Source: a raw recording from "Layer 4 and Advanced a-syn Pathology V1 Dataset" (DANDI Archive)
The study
Alpha-synuclein preformed fibrils, which seed Lewy-like aggregates, were injected into mouse primary visual cortex (V1), and neuronal calcium was imaged there in living mice months later. The files do not say which mice got fibrils and which, if any, were controls.

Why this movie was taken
It is one of many recordings collected to follow activity in layer 4 (3-6 months after injection) and, in another mouse line, at a later stage. This is a spontaneous activity run in Scnn1a-Cre:GCaMP8s mouse 1161, 6 months after injection; its injection is not stated. Two-photon imaging shows GCaMP8s, a calcium indicator mainly in layer 4 excitatory neurons, brighter when they fire; it does not label aggregates. Left: fluorescence, fixed contrast. Right: same field, dF/F against each pixel's 30th percentile in this clip, 0% (black) to +96% (white); fine speckle is noise, embossed edges are motion. The clip is a 59.6 s excerpt (raw frames 1621-2220 of 3000, 10 Hz), 4 raw frames averaged per frame (0.4 s), rigidly aligned and smoothed. Brief events are blunted. No scale; orientation may be rotated or mirrored. Nobody chose it for what it shows.

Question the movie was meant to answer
Which cells, if any, change in calcium signal during the run, when, and are changes isolated or shared?

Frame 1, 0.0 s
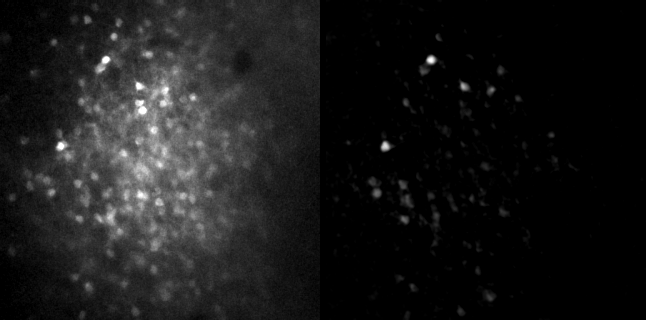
The excitatory neurons of layer 4 in mouse V1 are mostly near their own baselines here, with a sparse, scattered minority already raised. These cells normally receive visual input from the thalamus, excite one another locally, and pass activity on to layer 2/3, while inhibitory interneurons, not labelled here, limit how many fire together. Spikes open voltage-gated calcium channels, and GCaMP8s binds the incoming calcium and brightens, outlasting the spikes themselves. Dozens of round somata sit in a diffuse glow, probably neuropil plus out-of-focus cells; the dark round gap is probably a vessel.

Two well-separated somata show the strongest dF/F, a few others are moderately raised, and many are faintly raised, some barely above noise. Because the clip begins mid-recording, these cells may be firing now or still clearing calcium from earlier spikes. Some somata that are bright in raw fluorescence, such as the one below the upper-central active cell, show little dF/F, so their brightness probably reflects indicator level or steady calcium rather than a current transient.

The run asks whether spontaneous activity stays cell by cell or recruits the population together, as can happen with arousal or shared input. Fibril-seeded pathology could alter that balance, but this mouse's injection is unstated, and one frame cannot show synchrony.

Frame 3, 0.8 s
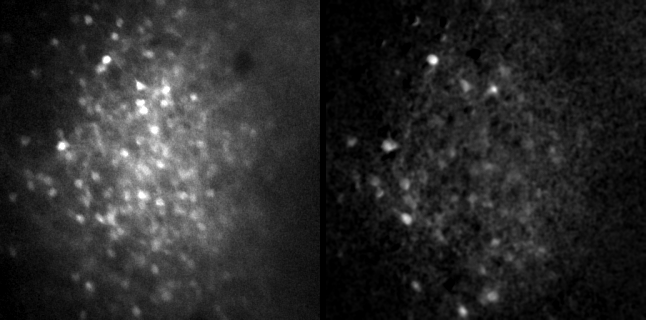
A few layer 4 neurons gain calcium while a weak, field-wide rise builds beneath them. The rise is visible at 0.4 s and stronger at 0.8 s. Shared synaptic drive could produce it by activating neuropil and out-of-focus cells, perhaps with an arousal change. However, it also reaches the cell-poor side and is not concentrated in somata, and the tissue shifts slightly, so a change in focus or background light could contribute. It is not yet evidence that the whole population is firing.

Against that background, one soma beside the upper-central active cell brightens, as do a lower-left soma and one at the bottom edge, probably reflecting new spikes. The upper-central cell itself fades, consistent with calcium clearance or movement out of focus. The uppermost bright soma stays high, whereas the far-left one looks smeared by the shift. The clear somatic increases therefore remain scattered, even though the background changes together.

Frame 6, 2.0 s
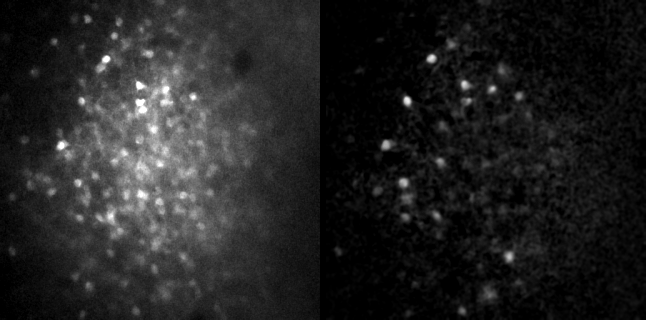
Layer 4 neurons are now being recruited a few at a time, while the shared background rise subsides. A left-side soma jumps within one frame at 1.2 s, then sags only slightly and is still high at 2.0 s, probably because it keeps firing. By 1.6 s, a soma on the upper left that was dark at 1.2 s has risen abruptly and the upper-central cell has brightened again. Somata near the center, at the lower left and in the lower field strengthen by 2.0 s. Such rises within one or two frames, confined to a soma, fit fresh spikes. The lower-left and bottom-edge cells raised at 0.8 s meanwhile dim as calcium clears.

The diffuse signal falls as these somata rise, so it does not simply track their activity. A brief volley of shared input could have started it and left some cells firing later, but a passing focus or light change remains possible. The partial, dark-edged signal just below the upper-central cell suggests residual movement, so that cell's recovery may be partly refocusing.

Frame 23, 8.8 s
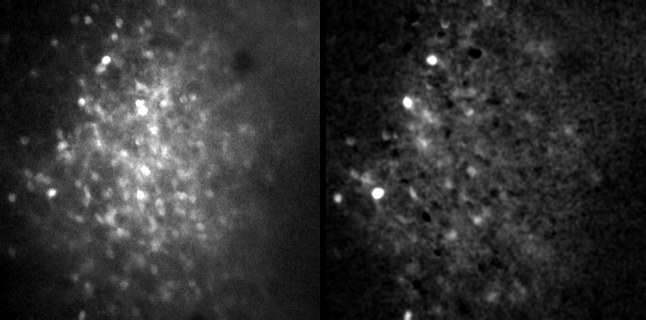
Layer 4 activity winds down to a lull, then returns with a shared rise. Recruitment first continues in turns: the far-left soma peaks near 3.2 s, and a central soma flares by 4.4 s and is already fading at 5.6 s. By 6.4 to 7.6 s most cells and the diffuse background have dropped to baseline or below, probably because shared drive to the local network weakened. Two upper-left somata remain high; the uppermost had dimmed by 4.4 s and recovered by 5.6 s, suggesting renewed spiking rather than one slow decay.

At 8.8 s a left-side soma that was dark at 7.6 s becomes intense, and somata at the left and bottom edges rise too, consistent with new spiking. The background climbs across the field, with hazy patches below the upper-left cell that could be neuropil. But other somata become dark pits, so the tissue has moved. As at 0.8 s, the rise accompanies movement: arousal could cause both, or a focus change could mimic it.

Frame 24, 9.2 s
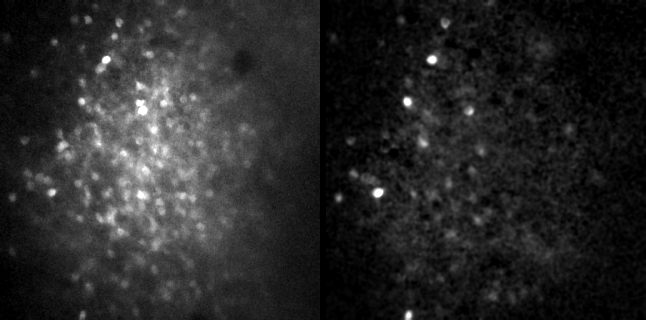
The field-wide rise begins to ebb, losing about a quarter of its height within 0.4 s, while a small set of layer 4 neurons keeps or raises its calcium. The two upper-left somata, the left-side soma and the bottom-edge cell stay intense after most dark pits fill in as the tissue settles back, and the last two stand out further from their surroundings than at 8.8 s. Their signals are therefore unlikely to be displacement artifacts, and the left-side cell's abrupt rise probably was a real burst of spikes that has not yet ended or only just has. The left-edge soma dims sharply, through fast clearance or partly the shift.

The background falls together with the recovery from movement, which fits a focus change. The fall is partial, so the fading calcium of neuropil after a volley of shared input fits as well. Of the hazy patches below the upper-left cell, one fades and the lower condenses into a partly lit soma, so that one was not purely neuropil. An upper-central soma also strengthens, perhaps from new spikes or refocusing. What stays strongest through the ebb is sparse and cell-specific.

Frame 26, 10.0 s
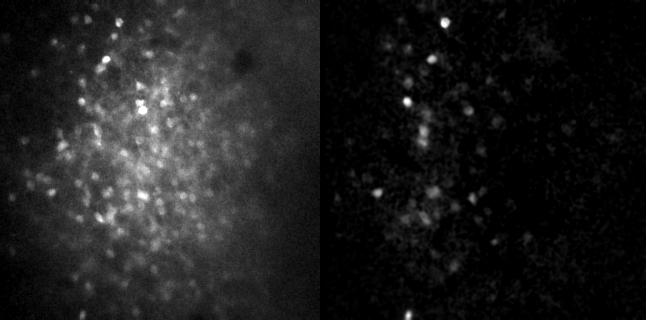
Activity in layer 4 passes to a different set of neurons as the earlier ones recover. The left-side cell that fired at 8.8 s is still intense at 9.6 s but clearly weaker by 10.0 s, and the higher of the two upper-left somata dims too. Both fit calcium clearance once spiking slows or stops. The lower of that pair and the bottom-edge cell stay high, probably because they are still firing.

Meanwhile a soma near the top edge jumps between 9.6 and 10.0 s, consistent with a fresh burst. Below the upper-left pair, the partly lit soma gains an adjoining bright neighbour, and several somata in the lower-central region rise modestly from 9.6 s. These neighbours may share thalamic input or excite one another, though residual refocusing could contribute to such weak signals. The background keeps falling, especially on the cell-poor side, so a field-wide light increase cannot explain these rises. Coordination here looks local and partial.

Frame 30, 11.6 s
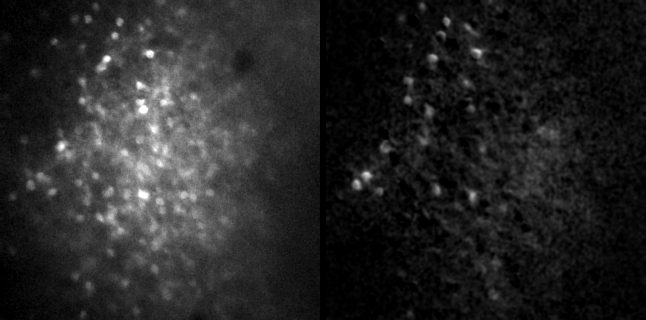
Layer 4 firing moves to new cells once more while the earlier set recovers, and a third shared rise begins. A soma at the very top edge is intense by 10.4 s, holds to 10.8 s, then fades. The lower upper-left cell and the bottom-edge cell dim steadily, fitting calcium clearance after spiking slows, and the weak lower-central group mostly subsides. At the far left, a cluster builds gradually from 10.4 s until two neighbouring somata stand out at 11.6 s, perhaps through shared input or local excitation. An upper-central soma instead jumps within the last 0.4 s, in raw fluorescence too, so it probably fired a burst.

The tissue shifts by 10.8 s while the background is still dark; the diffuse rise follows at 11.2 s and, relative to resting brightness, lifts cell-rich and cell-poor tissue almost equally, by about 5 to 10%. Sideways displacement alone therefore does not explain it. Movement-linked arousal driving neuropil is possible, but so is a focus or light change; most somata do not join in.

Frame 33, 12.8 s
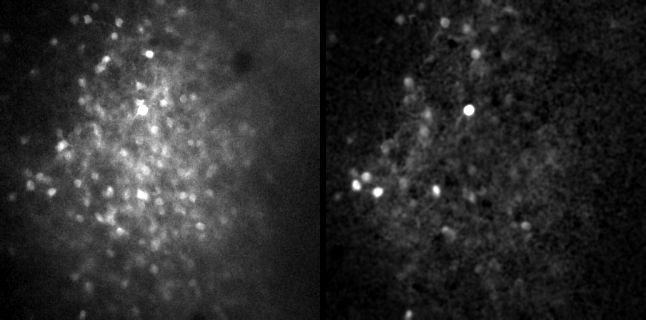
Layer 4 firing spreads within the far-left cluster and reaches separate cells elsewhere. The two far-left somata strengthen by 12.0 s. As the upper one starts to clear calcium by 12.8 s, a third neighbour, weak until 12.4 s, jumps. This staggered order fits shared input or local excitation, but cannot tell them apart. An already bright soma below the upper-central cell rises modestly at 12.4 s and becomes intense at 12.8 s, so high resting fluorescence does not mean a silent cell. A thin strand beneath it may be a dendrite. A left-central soma instead builds steadily, probably through continued spiking, while the upper-central cell peaks at 12.0 s and decays. The bottom-edge cell recovers and two lower somata join weakly.

The diffuse rise persists and by 12.8 s extends through the cell-rich left. It outlasts the sharpest displacement artifacts, making shared neuropil drive more plausible, though slow focus drift remains possible. Strong somatic responses are still sparse.

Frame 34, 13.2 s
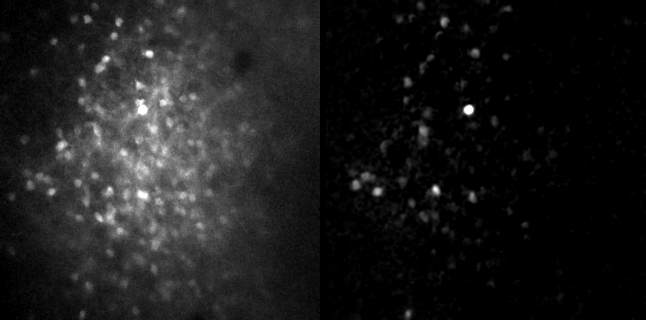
The third shared rise ends abruptly: the diffuse signal falls across both the cell-rich and cell-poor sides within 0.4 s, while a few layer 4 neurons keep their calcium high. The intense soma below the upper-central cell stays saturated, so it is probably still firing or has barely begun to clear calcium. The strand beneath it is no longer visible. If it was a dendrite, its calcium may have cleared faster than the soma's, or it may have left focus.

All three far-left somata dim together, despite their staggered rises, and the left-central soma weakens less. Calcium clearance fits, but part of each drop is probably lost background. A lower-central soma now stands out only because its surroundings have darkened; its own signal dips slightly, so it need not have fired again.

So sudden a collapse, about 16% of resting brightness, argues against slow focus drift. The fine pattern of somata changes no more than between other successive frames, which makes a quick focus change less likely too, so the end of a neuropil volley gains some ground, although a change in light reaching or leaving the tissue is not excluded. The persistent activity is again sparse.

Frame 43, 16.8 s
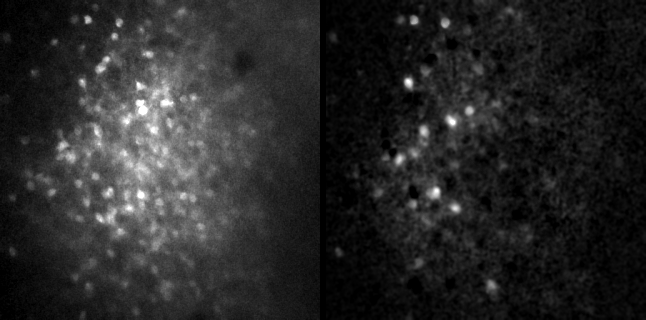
Layer 4 passes through a quiet spell, then recruits a new, scattered set of neurons as a fourth shared rise builds. At 13.6 s the background is almost gone, yet the soma below the upper-central cell stays saturated. It remains strong at 14.4 s and only moderate by 15.2 s, so its calcium long outlasts the diffuse signal, probably through prolonged spiking followed by clearance. The far-left cluster meanwhile clears its calcium.

A top-edge soma jumps from baseline at 14.0 s to near its peak by 14.8 s, during a small, brief diffuse rise, and then holds. A second left-central cell, modestly raised at 13.2 s and faded since, turns intense by 15.2 s as that small rise dips, suggesting renewed firing of its own. A soma below it jumps at 16.0 s. By 16.8 s an upper-left soma, a central one and two lower-central ones are also intense, as the earlier two fade.

The larger diffuse rise starts at 15.6 s with dark pits marking movement. Its gradual growth and the clustering of somatic onsets late in it fit shared, perhaps arousal-linked drive, but focus drift could still contribute; two somata fired before it began.

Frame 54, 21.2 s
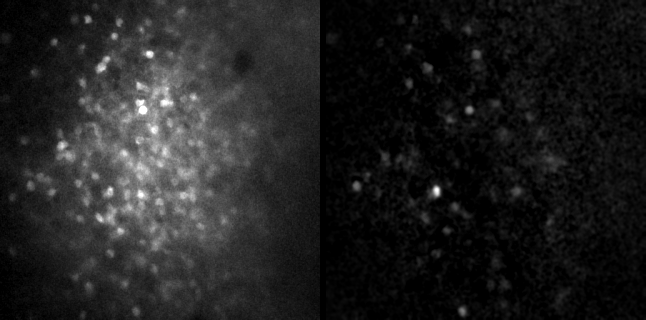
Layer 4 stays broadly active through two more diffuse surges, then falls into a lull. As the fourth rise grows to 17.6 s, a lower-left soma and the bottom-edge cell become intense, and the soma below the upper-central cell strengthens. All three remain elevated at 18.4 s, when the diffuse signal has dropped, so new spiking is likely. The diffuse signal returns at 19.2 s and falls again by 19.6 s. Both surges coincide with displacement artifacts, which keeps movement-linked arousal and a focus change equally open.

Recovery is staggered: the upper-left and lower-left somata dim over about two to three seconds, fitting calcium clearance after firing slows. Meanwhile a far-left soma builds to a peak near 20.4 s, and another upper-left cell flares then and has mostly faded by 21.2 s.

One lower-central soma dims at 20.4 s but is intense again at 21.2 s while its surroundings darken, probably a renewed burst. It shows that individual cells can still fire strongly when most of the population is quiet.

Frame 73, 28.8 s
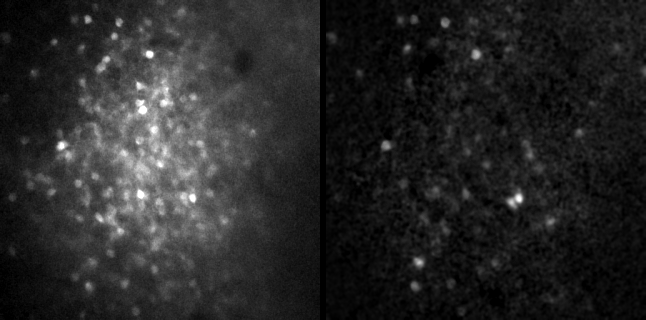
Layer 4 drops into a lull near 22.0 s, with fewer strongly active somata than in any lull so far, then recruits scattered neurons again. The lower-central soma clears most of its calcium as diffuse signal nearly vanishes, while a left-edge and a lower-left soma begin to rise and are bright by 22.4 s. By 23.6 s the diffuse signal is back and three somata near the top are strong; they stay elevated for seconds, suggesting repeated spiking.

The diffuse signal dips again at 25.6 s. The left-edge cell is near baseline in that dip and jumps only at 26.0 s, as the diffuse signal returns without visible displacement; the lower-left cell, already half recovered, strengthens with it. The two again rise together, perhaps through shared input, but they do not simply fire when the wider network is quiet.

By 27.6 s a soma in the right part of the cell-rich zone jumps, in raw fluorescence too, fitting a fresh burst. It stays bright at 28.8 s as its immediate neighbour strengthens, perhaps through shared input or local excitation, while a lower-left neighbour of the earlier cell rises as that cell fades. Strong activity remains sparse.

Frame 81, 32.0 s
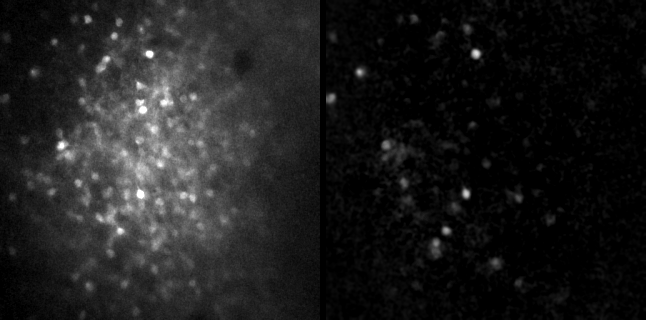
Layer 4 firing passes from the neighbouring pair to a lower-central group, then shared activity falls toward another lull. The pair clears its calcium over about three seconds. The later-recruited cell fades first, so the two need not spike in lockstep despite their overlapping activity. An upper-left soma jumps between 29.6 and 30.0 s, fitting a burst, and recovers gradually.

At 30.8 s a lower-central soma and two adjoining ones farther down rise almost together. All three peak by 31.2 s, suggesting shared input or local excitation, although displacement artifacts at 30.4 s leave some room for refocusing.

By 32.0 s diffuse signal has fallen across most of the field without obvious displacement, yet these cells and the upper-central one stay well above it, and haze lingers around the left-side soma. The left-edge soma of the earlier lulls rises only modestly near 31.2 s and is back at baseline by 32.0 s, so it does not simply come on as the network quiets. A different soma higher on the left edge jumps at 31.6 s, before most of the fall, and stays high at 32.0 s. Its onset therefore does not require the network to be quiet, but a focus change could still contribute.

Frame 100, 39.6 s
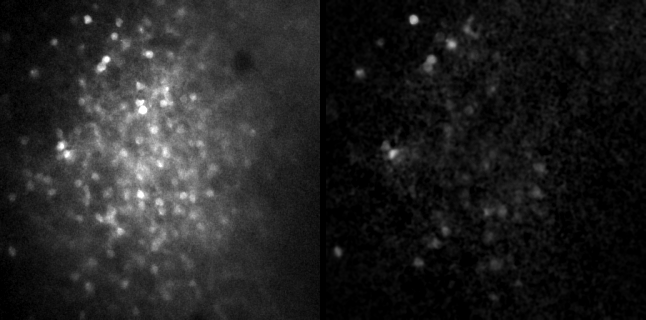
Layer 4 produces some of its strongest single-cell events around a time of very low shared activity. A brief diffuse rise interrupts the lull at 32.8 s, mostly on the cell-rich left and without displacement. In that frame the top-edge soma and one near the bottom jump from baseline, fitting bursts of spikes. By 33.2 s the diffuse signal is gone again, yet both stay intense for more than a second, probably through continued spiking. The left-edge soma of the earlier lulls also brightens from 32.8 to 34.0 s, while the one above it fades.

By 34.4 s, with the diffuse signal still below its usual level, two adjoining upper-left somata brighten together, perhaps through shared input or local excitation, so intense firing does not need a field-wide surge. Thin processes extend from the top-edge soma at 33.2 s and from the pair at 34.4 s, probably dendrites carrying calcium. They disappear while the somata stay bright, consistent with faster clearance in thin processes, though focus could contribute. The pair then recovers over several seconds, its lower member faster at first.

Diffuse signal returns by 36.0 s, vanishes at 37.2 s and recovers by 38.4 s. A left-side soma jumps at 36.4 s, before that lull, clears its calcium through it, then rises again by 39.2 s, suggesting renewed spiking.

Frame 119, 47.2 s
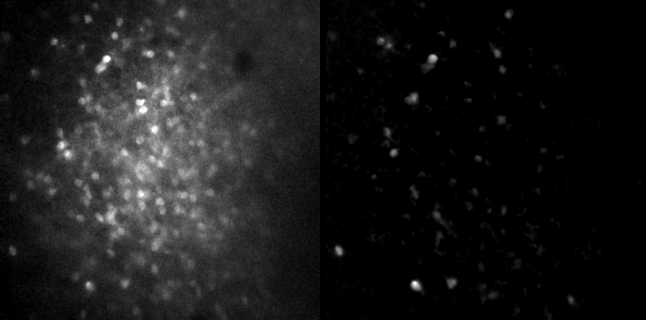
Layer 4 passes through several shared rises, each followed by a dip, while individual neurons keep their own timing. At 40.8 s the left-side soma nears its peak as diffuse signal spreads. By 43.2 s both have fallen far, yet an upper-central soma that began rising at 40.8 s and peaked at 42.8 s is still strong, suggesting continued spiking into the lull.

Diffuse signal jumps back at 44.0 s with no clear displacement, dips by 44.8 s, returns at 46.0 s as the tissue begins to shift, and is almost gone at 47.2 s. Movement therefore does not accompany every rise, although focus and neural drive remain hard to separate. An upper-left soma builds from 44.0 s to a peak at 45.6 s, then weakens. The adjoining upper-left pair brightens again at 44.0 s, but by 45.6 s the lower member has faded while the upper stays high, so shared input or coupling does not lock their spiking. Near the bottom, one soma flares at 45.2 to 46.0 s and dims as its neighbour becomes intense at 47.2 s, fitting a new burst during the collapse.

The left-edge soma, missing at 40.8 s, returns by 42.4 s and stays bright through the lull and the next rises, so its activity follows no fixed relation to the shared signal.

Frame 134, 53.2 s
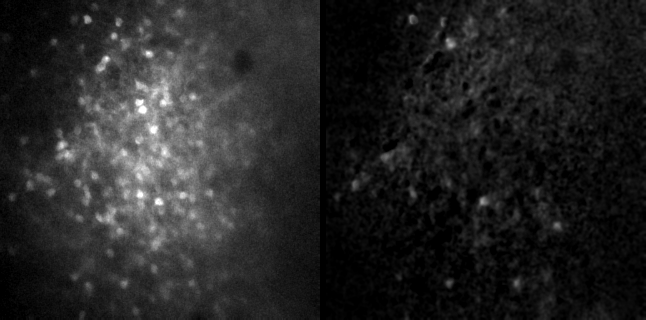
Layer 4 begins this interval in a lull, then passes through three diffuse rises while somatic firing weakens to scattered, modest events. The bottom cell and the left-edge soma are intense to 48.0 s. The diffuse signal then returns at 48.4 to 48.8 s with displacement, and both cells fall: the bottom cell is near baseline by 48.8 s and the left-edge soma declines over about two seconds. They fade while shared signal is high, which fits calcium clearance after spiking slows, though the shift may sharpen the drop. The bottom cell's neighbour jumps at 48.4 s as it fades, and remains bright to 50.4 s, so the two again fire in turn.

Diffuse signal dips at 49.2 s, rises at 50.4 s, nearly vanishes by 51.6 s and rebuilds by 53.2 s. An upper-central soma flares during that dip, and an adjacent one is also clear by 52.0 s, perhaps through shared input; both fade by 53.2 s. A lower-central soma climbs between 52.0 and 53.2 s, suggesting new spiking, while another soma near the top brightens. None of these later signals is strong, so the shared component can recur without strong somatic firing in this plane. Dark pits again accompany several rises, so movement-linked drive and focus change remain inseparable.

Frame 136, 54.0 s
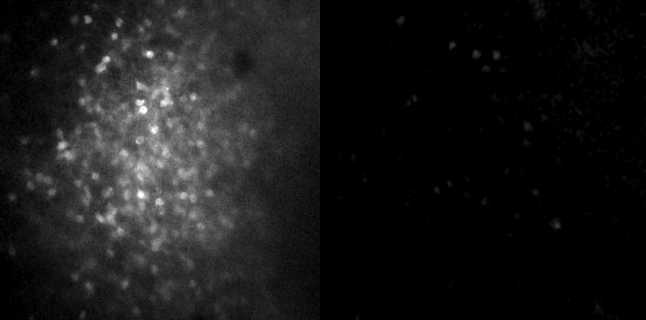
Layer 4 drops from a shared rise into one of its deepest lulls, with no strong firing left. At 53.6 s the diffuse signal is still present, clearest toward the cell-poor side, although most dark pits have filled in; it therefore outlasts the sharpest displacement. By 54.0 s it is almost gone. The end of shared drive followed by calcium clearance could explain this. The arrangement of somata stays the same and their contrast falls less than the haze, so the loss is mainly of diffuse signal; a slight focus or light change still cannot be excluded for so fast a fall.

The lower-central soma that rose at 52.0 to 53.2 s already weakens at 53.6 s, before the collapse, so clearance after spiking is likely there. The bottom soma fades with the collapse. Two neighbouring upper-central somata appear at 53.6 s and remain weakly visible at 54.0 s, when another shows just below them. They may have fired modestly on shared input, though refocusing could produce signals this small.

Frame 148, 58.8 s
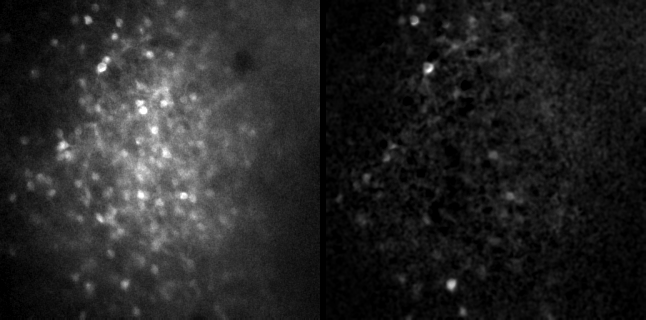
Layer 4 falls to its quietest state of the clip, then restarts with a few strong cells on another diffuse rise. A weak, edge-rich rise at 54.4 to 54.8 s is gone by 55.2 s. By 56.0 s the diffuse signal is at its lowest and almost no soma stands above baseline, probably because shared drive lapsed; a focus change could deepen the drop, and a slow fall in overall brightness of about 4% across the minute adds a little.

A bottom soma starts to rise at 56.8 s and is intense by 57.2 s, the first strong event in about six seconds, fitting a burst. It stays bright to 58.8 s, suggesting continued spiking. Its neighbour is also raised, strengthens by 58.0 s and fades by 58.8 s. They are the earlier bottom pair, so the two do not always fire in turn. A top-edge soma is modestly raised from 57.2 s.

At 58.8 s the lower member of the upper-left pair jumps, in raw fluorescence too, without a matching rise in its partner. Dark pits mark movement, but probably cannot explain so strong a gain. Strong activity is still sparse and cell-specific, and the shared component remains ambiguous.

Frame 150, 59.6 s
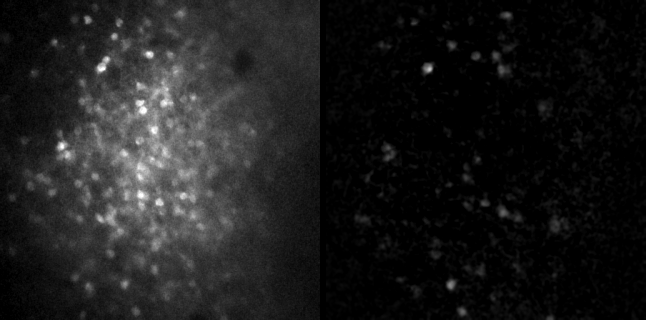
Layer 4 ends the clip with a small group of neurons joining in weakly just before the last diffuse rise collapses. The lower member of the upper-left pair peaks at 59.2 s and weakens by 59.6 s, while the bottom soma dims from 58.8 s onward, both fitting calcium clearance after their bursts. Around 59.2 s several upper-central somata and a loose lower-central group appear, and most remain at 59.6 s although the diffuse signal is nearly gone. Their near-joint onset suggests modest firing on shared input, but the tissue is also settling out of a displacement, so refocusing could produce signals this small.

Over the whole minute, strong changes were mostly cell by cell, sometimes shared by neighbours, and no clear volley recruited most somata. The field-wide component tended to be higher when the tissue was displaced, but some of its largest steps, such as 32.8 and 44.0 s, came without visible sideways shift. In V1 layer 2/3, neuropil varies together over at least 200 micrometres and more than cells do [PMC5519560], so shared neuropil drive is plausible here, yet focus or light change is not ruled out. With injection status unknown and aggregates unlabelled, none of this can be attributed to alpha-synuclein.

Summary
Layer 4 excitatory neurons receive thalamic input and excite one another, while inhibition, unlabelled here, limits joint firing. GCaMP8s reports the calcium that enters with spikes. For most of this minute, a small, changing set of neurons carried the strong signals. Somata often brightened within one or two frames, fitting bursts, then dimmed over about one to several seconds as calcium cleared. Firing moved from the left-side and upper-left cells (8.8 to 10.0 s) to a far-left cluster (11.6 to 12.8 s), then to scattered cells (16.8 s). Weak diffuse rises recurred, for example at 0.8, 8.8, 11.2 to 12.8, 15.6 to 17.6, 32.8, 44.0, 48.4 and 58.8 s. The diffuse signal tended to be higher when the tissue was displaced, but the steps at 32.8 and 44.0 s came without visible sideways shift. Lulls followed, the lowest near 6.8 and 56.0 s. Some strong somatic events began or persisted in lulls (33.2 to 34.4, 47.2 s). From 51.6 to 56.8 s no soma was strong although diffuse rises continued. The clip ended with modest joint activity (59.2 to 59.6 s) as diffuse signal faded.

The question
Partly answered. Many layer 4 neurons changed, and strong changes were mostly isolated and staggered: top-edge and upper-left somata at 10.0 s, the soma below the upper-central cell at 12.8 to 13.6 s, and bottom and left-edge somata at 47.2 s. Some were shared locally, as in the far-left cluster (11.6 to 12.8 s), the scattered group at 16.8 s and the upper-left pair at 34.4 s. Even at the busiest moment (18.0 s) only about ten somata stood more than 40% above their surroundings. Whether the diffuse rises are shared neural activity remains unresolved, because focus or light could change; fluctuations of similar size occur in other recordings of this dataset. Brief or weak events may be missed, and unknown injection status prevents any conclusion about alpha-synuclein.

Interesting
1. The adjoining upper-left somata brightened together at 34.4 and 44.0 s, but only the upper stayed high at 46.0 s, and only the lower rose at 20.4 and 58.8 s. They may share some inputs without locked spiking. Confidence is moderate, since signal could spill between them. Neuropil-corrected traces across the full run and paired patch recordings would test this.

2. Diffuse signal rose even on the cell-poor side, by nearly the same fraction of resting brightness (about 17 to 20%) in most dim and bright tissue, which does not suit an added uniform glow. Neuropil in V1 layer 2/3 also varies together over long distances [PMC5519560], so shared neuropil activity is plausible, but a focus or illumination change could scale brightness in a similar way; confidence in each is low. Recording pupil and running alongside a calcium-insensitive red marker, with axial motion measured, would separate them.

3. The left-edge soma was bright in some lulls (22.4, 34.0, 47.2 s), silent in others (6.8, 13.6, 32.4, 56.0 s), and bright in some diffuse rises (26.0, 36.0 s). It probably follows input of its own rather than the shared signal, though focus may mislead us. Confidence is moderate. Volumetric imaging over longer runs, with visual responses mapped, would help.

